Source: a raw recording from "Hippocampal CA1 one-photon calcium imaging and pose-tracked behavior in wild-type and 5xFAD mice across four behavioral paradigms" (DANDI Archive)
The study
A data collection made for asking how CA1 cells represent place, movement, objects and context across days, genotypes and treatments. Mice explored open fields or did a contextual fear task; some received saline or the NMDA-receptor blocker MK-801.

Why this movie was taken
It is one recording of many, not chosen for its content. A 12-month-old male 5xFAD (Alzheimer's model) mouse freely explores a round 98 cm arena on day 1 of 3, with no injection that day (its MK-801 comes on day 2). A head-mounted miniscope films dorsal CA1 through a GRIN lens; GCaMP6s brightens as calcium rises in active neurons. Left: fluorescence. Right: local rise above each pixel's 30th percentile in the clip, diffuse background removed, black 0 to white +33.5%; field-wide changes show only on the left. The clip lasts 59.43 s, starting 338 s into the session; each of 178 frames averages 10 (about 0.34 s), blurring fast events. Pixels 2.53 µm. Motion-corrected by the authors; lossy compression leaves blocky texture. Scored behaviour: centre zone throughout, speed 0-3 cm/s.

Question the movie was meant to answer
Which places in the CA1 field change in fluorescence, when and for how long, while the mouse is in the open field?

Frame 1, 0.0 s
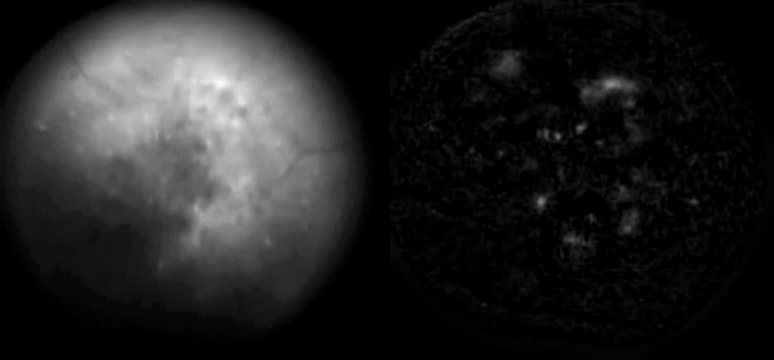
Dorsal CA1 is a thin sheet of tightly packed pyramidal cells that integrate input from CA3 and entorhinal cortex, with local interneurons shaping when they fire. When a cell fires a burst, calcium enters through voltage-gated channels and GCaMP6s brightens, then fades over a second or more as calcium is cleared and the slow indicator unbinds. In other work, many CA1 cells fire at particular places during running, whereas during pauses they often join brief synchronous population events. This mouse is slow or still, so the clip probes which cells become active with little movement. Amyloid can push CA1 either way: in freely moving APP/PS1 mice it drove hyperactivity during exploration but suppressed activity in quiet wakefulness (PMC9723144). One animal cannot show a genotype effect.

The network is already active, and sparsely so: a few compact, roughly soma-sized spots stand above their own baseline, including a short row near the centre and an isolated one below it, while most of the field is quiet. Broader patches, the strongest an arc above that row, probably combine several cells, neuropil or out-of-focus neurons. These transients may have begun before the clip. The uneven raw fluorescence, crossed by dark vessels, probably reflects expression, depth and illumination more than current activity.

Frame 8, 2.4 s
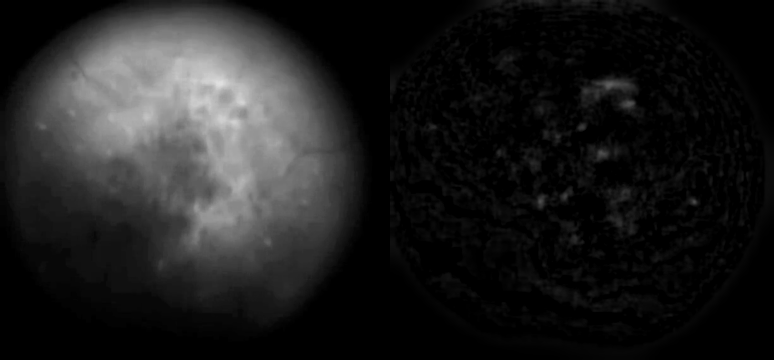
CA1 activity is passing from one small set of cells to another, with staggered onsets rather than one shared burst. The short central row and the broad patch to its upper left mostly fade within about 1-2 s, as expected when firing stops and calcium is cleared while GCaMP6s unbinds. Meanwhile, a cell beside the isolated one switches on between 0.7 and 1.3 s, then loses about half its signal by 2.4 s, which probably reflects a single brief burst. A compact source under the right end of the arc also brightens by 1.3 s but stays up, and another near mid-field appears around 2.0 s.

The isolated cell and the arc dim more slowly, so they probably kept receiving some spikes or began with larger calcium loads. The arc's new spot rises while the rest of it falls, supporting the earlier reading that it combines several sources. Separate onsets argue against a single synchronous population event, although ordering within each 0.34 s frame is lost.

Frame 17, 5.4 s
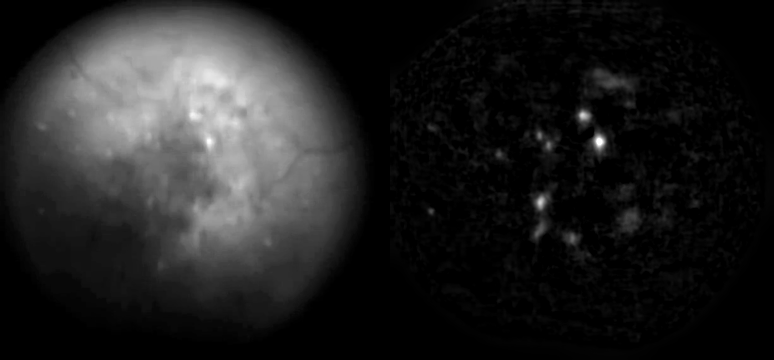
CA1 is recruiting more cells, and more strongly, first one after another and then several at once. A cell below the left end of the arc begins to brighten by 3.4 s, is strong by 3.7 s, peaks near 4.0 s and then declines slowly, losing only about a fifth of its signal by 5.4 s. So slow a fall suggests a large calcium load, perhaps with a few late spikes. Its lower neighbour is only faint at 4.7 s but is the strongest source by 5.0 s, and both stand out in the raw fluorescence, so these are robust transients.

In that same 0.34 s frame at 5.0 s, the formerly isolated cell brightens again, probably from new spikes adding to residual calcium, and a weaker source appears just below it. In the cluster left of centre, one source fades while another joins.

The spread of onsets from 3.4 to 5.0 s argues against one ripple-like event, which typically lasts around a tenth of a second, but the grouped step at 5.0 s across separated sites could reflect a brief shared input. CA1 pyramidal cells excite each other only sparsely, so the successive onsets probably reflect changing CA3 or entorhinal input, or coincidence, rather than cell-to-cell spread.

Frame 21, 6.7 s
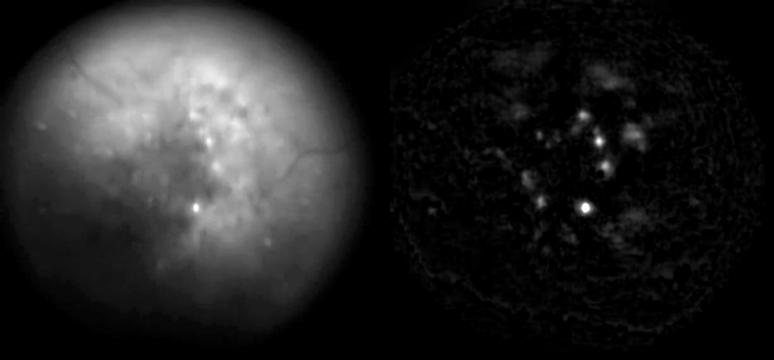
One CA1 cell now fires hard. It was dark at 5.4 s, is clear at 5.7 s and becomes the strongest source by 6.0 s, standing out in the raw fluorescence too. Such a steep rise probably reflects a dense burst whose calcium entry outpaces clearance. It stays bright to 6.7 s, but both views are saturated at its centre, so slow decay and continued spiking cannot be told apart.

Earlier cells are winding down together: both cells of the pair beneath the arc lose roughly a quarter of their raw signal between 5.4 and 6.7 s, and the formerly isolated cell and its lower neighbour fade.

By 6.7 s a cell just below the pair switches on, while broader patches to its right and left, faint at 6.4 s, strengthen. These onsets cluster more than before, perhaps through shared input, though a ripple cannot be inferred. The whole raw field has also brightened by about 10% since 4 s while the tissue holds still, so the faint contours at 6.7 s follow this diffuse rise rather than motion. It could be pooled neuropil and out-of-focus activity, or a change in blood flow or light.

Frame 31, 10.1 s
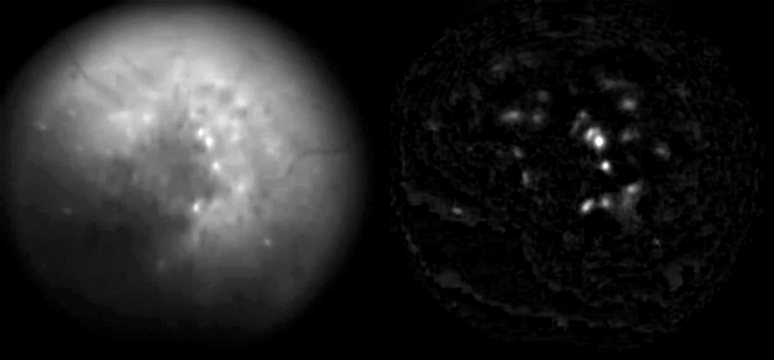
CA1 keeps passing activity between cells, and by 10.1 s several sources across the field come on together. The cell just below the pair proved robust: it is saturated by 7.1 s, then fades slowly and is still bright at 10.1 s, as calcium clearance and GCaMP6s unbinding would predict, perhaps with some late spikes.

The hard-firing cell's spot becomes elongated toward its upper right by 7.7 s while nearby cells stay in place, so an adjacent neuron roughly one cell width (about 16 µm) away probably joined it rather than the tissue shifting. Their shared signal is fading by 9.1 s.

The lower cell of the pair dims by 7.7 s, a source just beside it strengthens by 8.4 s, and the lower cell itself is bright again by 10.1 s, which suggests renewed firing on residual calcium.

Between 9.4 and 10.1 s, new sources appear to the upper left, to the upper right and beside the fading hard-firing cell. Their spread and timing make shared input plausible, but cannot identify a ripple. The diffuse raw glow has risen further over the same seconds, to about 13% above its 4 s level, and the faint bands in the dark lower field follow that glow.

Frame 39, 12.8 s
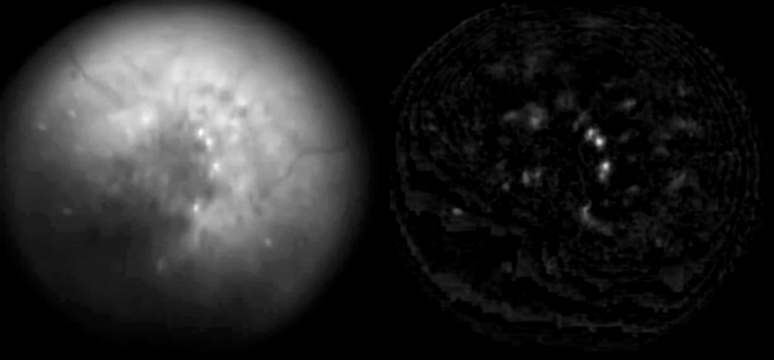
CA1 recruits fewer new cells now, and most of the group that came on around 10.1 s is decaying. The sources beside the hard-firing cell, with the haze around them, lose about a third of their signal between 10.4 and 11.1 s and roughly two thirds by 12.4 s, as expected if a brief shared drive ended and calcium was cleared. The hard-firing cell's own spot fades at about the same rate, so it too has probably stopped firing.

The lower cell of the pair leaves saturation slowly and is still visible at 12.8 s, so late spikes may be slowing its decline. The cell just below the pair dims by 11.1 s as a neighbour directly beneath it appears, then brightens again by 11.8 s, probably from renewed firing. To the left, a double source rises by 11.1 s and weakens by 12.4 s, while an upper-left source strengthens, then spreads into a dimmer patch.

The diffuse raw glow dips at 11.1 s, then climbs steeply to 12.8 s, so pooled input or a non-neural brightening is building even as single cells decay. A faint curved streak appears at and below the hard-firing cell's site at 12.8 s with no measurable tissue shift, so it is probably a weak new calcium signal.

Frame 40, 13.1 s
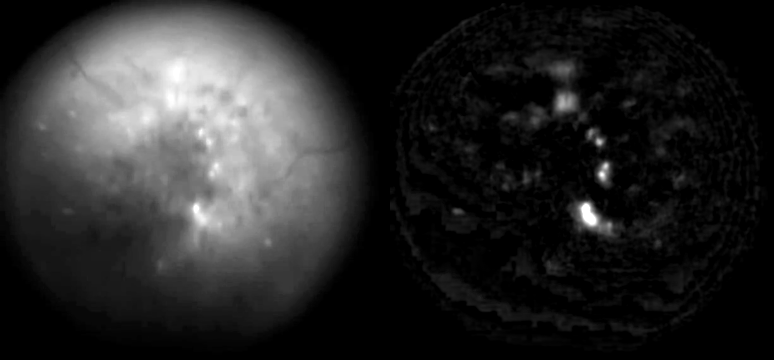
CA1 produces its broadest grouped onset so far: separate sites switch on within about one 0.34 s frame. The hard-firing cell becomes active again together with a neuron on its lower right, about 23 µm away, saturating as a two-lobed spot with a dimmer tail; both lobes stand out in the raw fluorescence. This partner lies on the opposite side from the neuron that joined at 7.7 s, so it is probably a different cell. Two broad patches above the pair also appear in both views; their size suggests several cells, neuropil or out-of-focus neurons. Meanwhile, the cell directly beneath the one below the pair brightens as its upper partner changes little.

The pair itself and the double source to the left keep fading without moving, so tissue shift does not explain these rises. The streak at 12.8 s follows the same curve as the new signal, so it was probably the transient's start.

The onset rides on a diffuse glow that now reaches about 15% above its usual level across the whole raw field. Near-simultaneous onsets suggest a brief shared drive, perhaps from CA3. A ripple-related event is possible in a slow mouse, but needs electrical recording to confirm.

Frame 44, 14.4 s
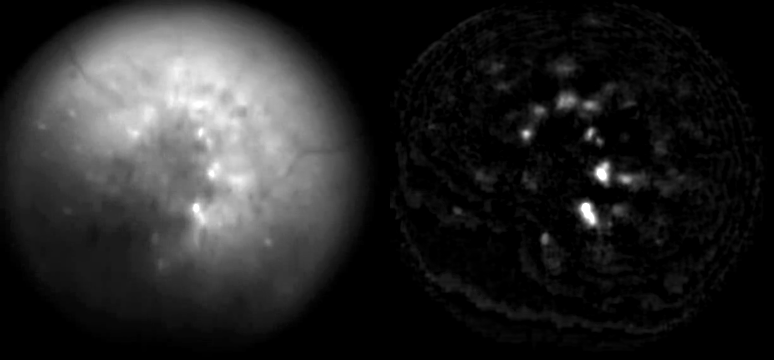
CA1 follows the grouped onset at 13.1 s with staggered recruitment, so the shared drive, if there was one, was not the end of the episode. The hard-firing cell and its lower-right neighbour stay saturated but their spot narrows by 14.4 s, and their tail and the two broad patches fade, which fits falling calcium after a brief burst. The cell directly beneath the one below the pair instead keeps brightening, saturating by 13.8 s, and probably went on spiking through this second.

Around them, a source left of the broad patch appears at 13.4 s and dims as a cell further down and left rises from 13.8 s, at the same spot as a cell active at 3.4 s. Others join to the patch's right and beside the saturated lower cell by 14.1-14.4 s. Fresh input to different cells probably explains this order better than spread between neighbours. The lower cell of the pair dims while the source that joined beside it at 8.4 s brightens by about half, probably from renewed spiking. Well down and left of the hard-firing cell, a separate cell switches on at 13.4 s and peaks near 13.8 s, with a diffuse extension toward its lower right. That extension rises with the cell while the tissue holds still, so it is probably a process, neuropil or a second cell.

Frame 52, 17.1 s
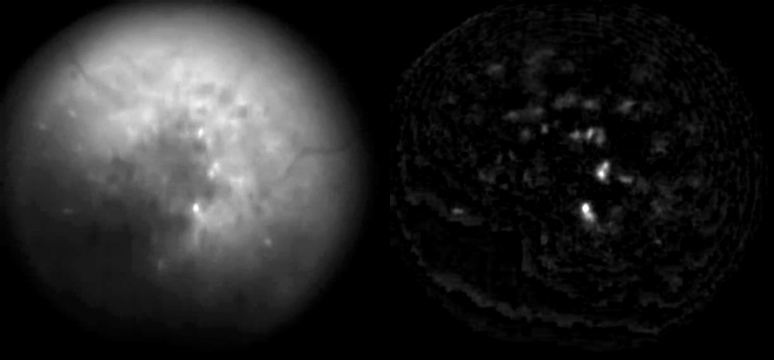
CA1 is now mostly clearing calcium, with one further staggered round of recruitment during the decline. The cell just below the pair brightens slightly at 14.8 s, probably from a few more spikes. It and the cell beneath it then leave saturation gradually and are still bright at 17.1 s, as expected when large calcium loads are cleared and GCaMP6s unbinds, perhaps with occasional late spikes.

The hard-firing spot's lower lobe fades before its compact upper lobe, supporting the earlier reading that it contains two neurons with different firing histories.

By 15.4 s the cell below and left of the broad patch has lost half its signal as a broad, elongated patch rises above it, also visible in the raw fluorescence; its size suggests several cells, neuropil or out-of-focus neurons. A source joins just left of the pair by then, and the pair's own lower cell brightens again by 15.8 s. These two are dimming by 17.1 s, so their drive was probably brief.

The diffuse raw glow peaks near 15.4 s, about 18% above its usual level, then falls to 11% by 17.1 s. It outlasts the grouped onset and covers quiet tissue too, so it is not just the sum of the bright cells; pooled neuropil, blood flow or light could each contribute.

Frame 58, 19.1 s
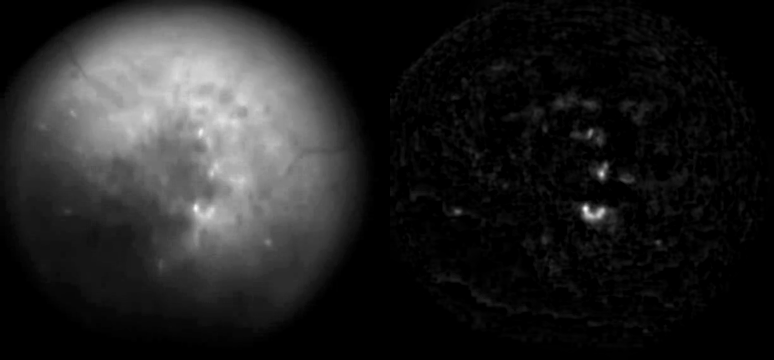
CA1 confines its new activity to the hard-firing cell's immediate surroundings while most other active cells clear calcium. From 18.1 s, signal appears to the right of that cell, and by 18.5 s the lower part and a new right arm are bright, completing a U that also stands out in the raw fluorescence. Neighbouring sources stay in place, so tissue shift does not explain it. A third neuron probably fired as the lower one was re-excited, although one curved process or cells grouped around a dark vessel could look similar. The dim haze at its lower right rises with it and weakens by 19.1 s, which suggests neuropil or out-of-focus cells.

The U has dimmed only slightly by 19.1 s, consistent with slow GCaMP6s decay. The pair, the two cells below it and the broad patches fade without visible new onsets, so this drive was local rather than shared across the field. The earlier haze above the patches is nearly gone by 17.5 s and remains uninterpretable.

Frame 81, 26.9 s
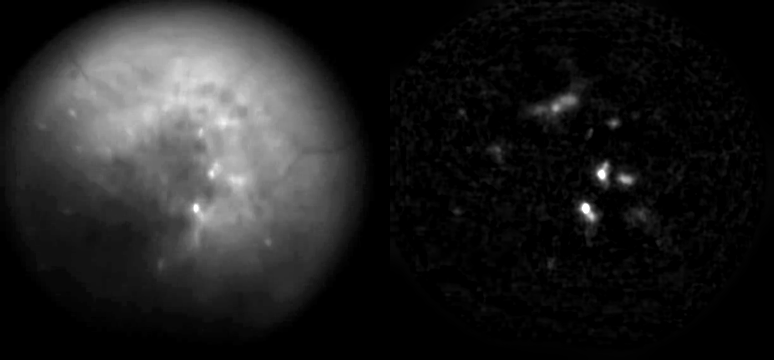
CA1 passes through a lull and then re-engages much of the same small set of cells, one site after another. The U around the hard-firing cell fades to a trace by 22.8 s. A cell left of the pair peaks near 20.5 s and has lost half its signal by 22.8 s, so drive was probably weak. At 21.2 s a few faint sources step up together: one right of the two cells below the pair, one far to the left, and a short leg beneath the U. The mouse is nearly still for these seconds and the diffuse raw glow is back at its usual level.

Between 22.8 and 24.2 s, the two cells below the pair fire strongly enough to saturate, while a source right of the pair also brightens. The hard-firing cell and its lower-right neighbour follow together at 24.8 s, and a source right of the two cells by 26.5 s. Staggered onsets again suggest successive inputs, and the repeated use of these cells suggests they are readily excited now.

The U's right arm stays dark when its left lobes saturate, supporting a separate third neuron there rather than one curved process. The lower lobe again dims faster than the upper, probably reflecting less firing. The broad patch above changes from rounded to elongated, as expected if it mixes several sources.

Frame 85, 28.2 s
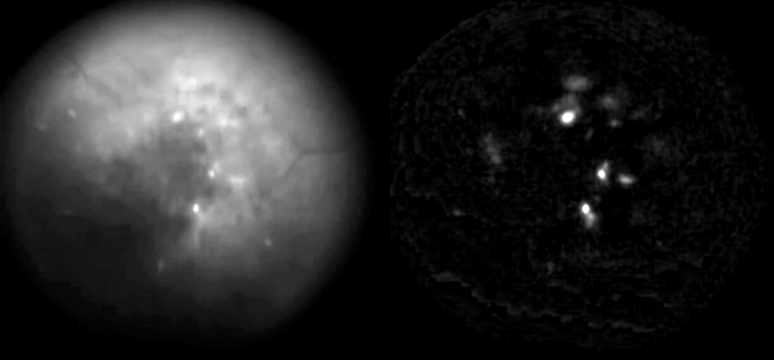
CA1 brings in another strongly firing cell while the recently re-engaged set slowly clears calcium. Just beneath the right end of the elongated patch, a compact source is absent at 27.5 s, moderate at 27.9 s and saturated by 28.2 s. It is also bright in the raw fluorescence, so it is probably one neuron firing a dense burst. The patch's left extension fades as this cell rises, so its parts again behave as separate sources.

Broader signals strengthen above the patch from 27.5 s and to its right from 27.9 s, probably from several cells, neuropil or out-of-focus neurons. Shared input could link them to the new cell, but their onsets are staggered. The faint patch far to the left also persists from frame to frame without tissue shift, so it is probably weak real activity.

The hard-firing cell and the two cells above it shrink only slightly in their saturated cores, which fits slow GCaMP6s decay, perhaps with late spikes.

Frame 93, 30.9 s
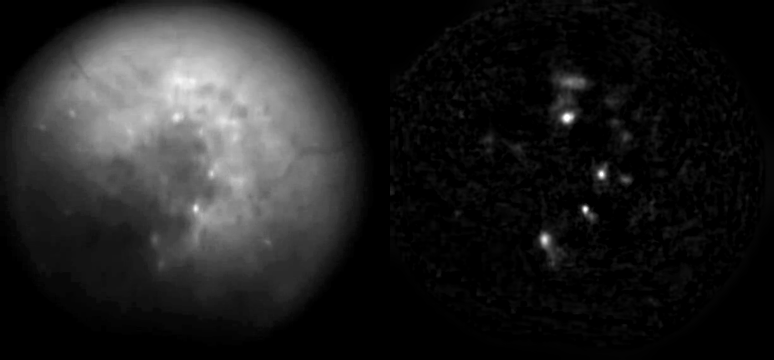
CA1 is mostly clearing calcium, then re-fires a cell last active at 13.8 s. Down and left of the hard-firing cell, nothing stands out at 29.9 s, a weak source appears by 30.6 s, and a strong one by 30.9 s, at the same site and with a similar dimmer tail to its lower right. It also shows in the raw fluorescence, while neighbouring cells stay in place, so it is probably the same neuron starting a second burst; the tail, present both times, could be a process, neuropil or a second cell driven with it. The quiet tissue between it and the hard-firing cell gives no sign of local spread, so separate input is more likely.

The cell beneath the elongated patch, the two cells below the pair and the hard-firing spot shrink gradually, and the source right of the two cells dims. The hard-firing core has stayed bright for over 5 s after its 24.8 s onset, so some late spiking is likely, although saturation of both views hides when its decline began. The broad signal at the top weakens until 30.6 s, then widens and recovers a little at 30.9 s, so some of its sources probably receive new drive, while the patches to its right and far left weaken.

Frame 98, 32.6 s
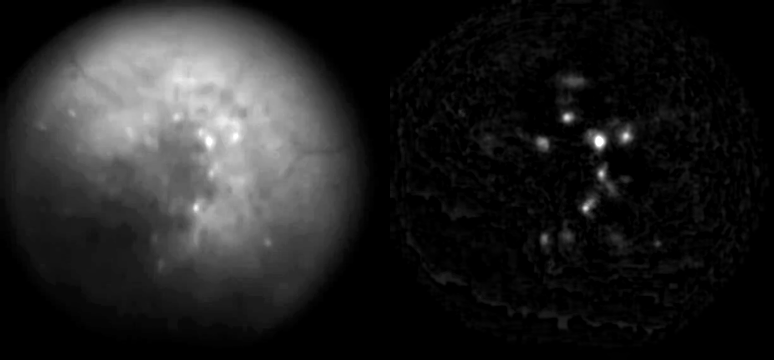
CA1 shifts from clearing calcium to a clustered recruitment around the still-fading cells. The down-left cell is already dimming by 31.2 s and its tail fades, so its burst was probably short. The cell beneath the elongated patch and the hard-firing cell also wane.

A weak source to the upper right of the cells below the pair strengthens from 31.6 s and is clear by 31.9 s. At 32.2 s a cell beside it, at the site of the pair's lower cell, switches on, then saturates by 32.6 s and stands out in the raw fluorescence, probably from a dense burst. A left-hand source rises over the same two frames. Signal also appears at the hard-firing cell's upper right, where an adjacent neuron joined at 7.7 s, so that neuron probably fires again weakly.

One source leads, but several join within about 0.7 s across separated sites, so shared input is plausible; a ripple remains unproven. The diffuse raw glow rises slightly with them, and the contours in the dark lower field follow that glow. The faint new patches beside the down-left cell persist for several frames, so they are probably weak activity.

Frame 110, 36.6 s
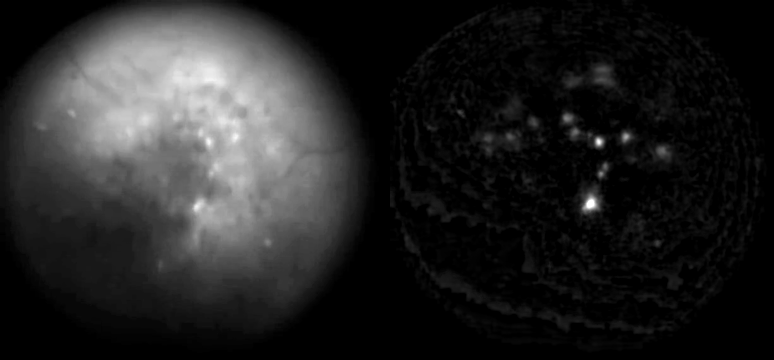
CA1 first clears calcium from the clustered recruitment, then fires the neuron adjacent to the hard-firing cell and draws in more cells around the field. The strongest cell, the pair's lower one, stays saturated through 33.9 s and then shrinks slowly, while the left-hand source fades much sooner, as expected if it carried less calcium. The hard-firing cell is only a trace by 34.6 s. At 35.3 s a strong source appears about 16 µm to its upper right, where a neighbour joined at 7.7 s, and it saturates by 35.6 s with matching brightening in the raw fluorescence. Other cells hold position, so this is probably that neighbour firing its own dense burst rather than the hard-firing cell reigniting.

Around it, a source at the far right is faint at 35.3 s and clear by 35.6 s, when a cell beside the one beneath the elongated patch and a broad signal at the top also appear. These onsets across quiet tissue, within about one frame of the neighbour's burst, suggest shared or rapidly successive input, not local spread. Left-hand patches join by 36.6 s as the diffuse raw glow rises about 7% above its usual level, so their faintest parts may belong to that glow.

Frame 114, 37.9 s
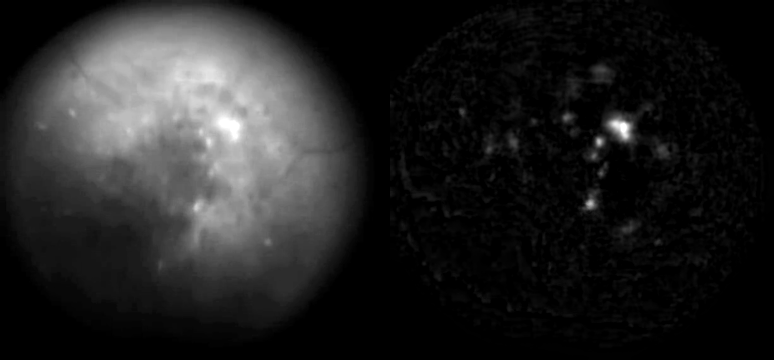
CA1 now fires a tight local group of cells while the hard-firing cell's neighbour clears calcium. The compact source to the right of the pair's site is steady through 37.3 s. By 37.6 s it is joined by bright lobes above it and to its upper left, and these saturate by 37.9 s. They also stand out in the raw fluorescence while nearby cells hold position, so this is calcium entry rather than tissue shift. Separate lobes around a spot that was already active suggest two or three neighbours bursting together, with neuropil or out-of-focus cells adding the surrounding glow. Shared input to the group is plausible, but only a dim patch to the lower right of the hard-firing site rises alongside it, so little suggests a field-wide event.

A cell just below the one at the pair's site appears by 37.3 s and stays modest, probably from a few spikes. The far-right source holds until 37.3 s, then fades. Two left-hand patches persist as the diffuse raw glow falls, making local activity there more likely.

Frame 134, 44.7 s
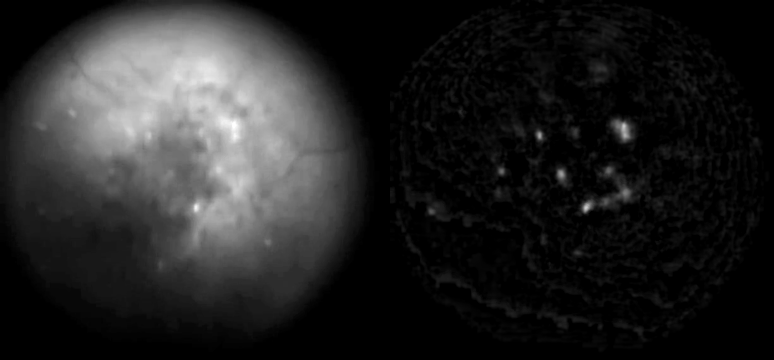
CA1 fires a new mix of cells as the tight upper group winds down, and several cells then reactivate separately. By 38.9 s, the hard-firing cell's upper-right neighbour is strong again, a cell to the upper left is saturated, and the down-left cell has returned with its faint tail. These grouped onsets make shared input plausible, but their later courses differ. At 40.3 s the bright spot extends back within one frame to the hard-firing cell itself while nearby cells barely move. The saturation lasting past 42 s is therefore probably two adjacent neurons firing in turn rather than one long burst. The down-left cell fades to a trace by 43.6 s.

The upper group dims to 41.3 s, then brightens at 41.6 s in both views alongside the upper-left cell, probably from renewed bursts on residual calcium. A compact source further up and left, part of the short row seen at the start, turns on then too, while the far-left one flickers.

By 43.6 s a source joins the hard-firing cell's right side, at a site also active near 10 s, and signal extends into a diagonal band by 44.7 s as that cell dims. Its parts start at different times, which favours separate neurons over one process.

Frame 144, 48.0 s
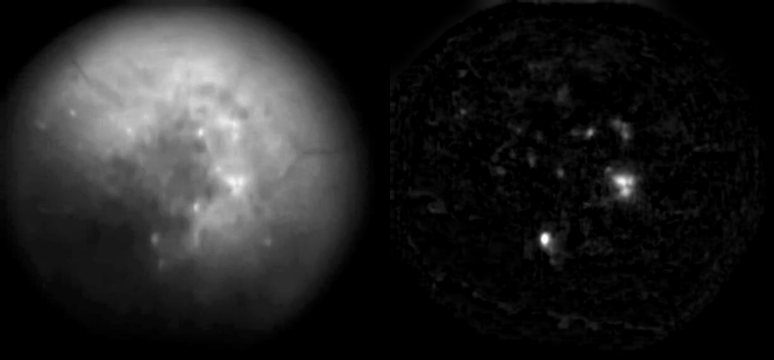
CA1 hands activity from the hard-firing cell to neighbours up and to its right, and re-fires the down-left cell. As the hard-firing cell clears calcium and fades to a trace, the far end of the diagonal band sharpens into a compact source by 45.3 s while the middle of the band dims. Those opposite courses favour separate neurons over one process.

Between 46.3 and 47.0 s, lobes join above that source, and by 48.0 s they form a saturated cluster, also bright in the raw fluorescence. Several adjacent cells are probably bursting, with some neuropil glow. Over the same 0.7 s, the down-left cell goes from near dark to saturated, at the same site and with a similar lower-right tail as near 13.8, 30.9 and 39 s, which suggests a fourth and stronger burst. Shared input is plausible, but the cluster's continued growth suggests further drive. The diffuse raw glow, about 8% above its usual level since 44.7 s, drops to 2% by 48.0 s while the cluster brightens, so the two do not share one source.

Elsewhere, weak left-hand cells come and go and the upper group slowly fades. A source to that group's left appears by 45.7 s, gains a neighbour by 47.0 s, then fades first.

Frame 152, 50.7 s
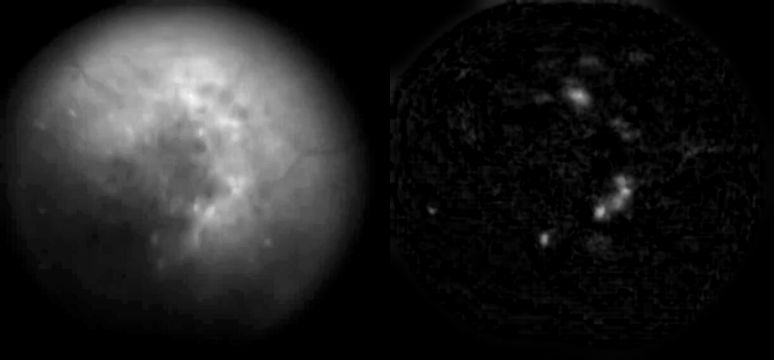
CA1 adds cells along a second diagonal chain while the cluster and the down-left cell clear calcium. About 40 µm to the right of the hard-firing cell, where the right arm of the U lit up at 18.5 s, a source is absent at 48.3 s, weak at 48.7 s and saturated by 49.0 s, and it also shows in the raw fluorescence. It loses half its raw signal in about 1.7 s as its neighbours hold position, so this was probably a brief, dense burst of that arm's neuron; the hard-firing cell itself stays dark. By 50.7 s the gap between it and the dimming cluster fills in, forming a diagonal band close to the earlier one but with a different lower end and middle. A middle portion rising while both ends fall again favours separate neurons there, possibly with neuropil.

The cluster loses its surrounding glow by 49.0 s before its lobes fade, and the down-left cell declines steadily, as expected once strong firing ends. Near the top, a broad patch, faint at 49.4 s, strengthens sharply by 50.7 s in both views, probably several or out-of-focus cells. The band's middle rises at the same time, so shared input is possible.

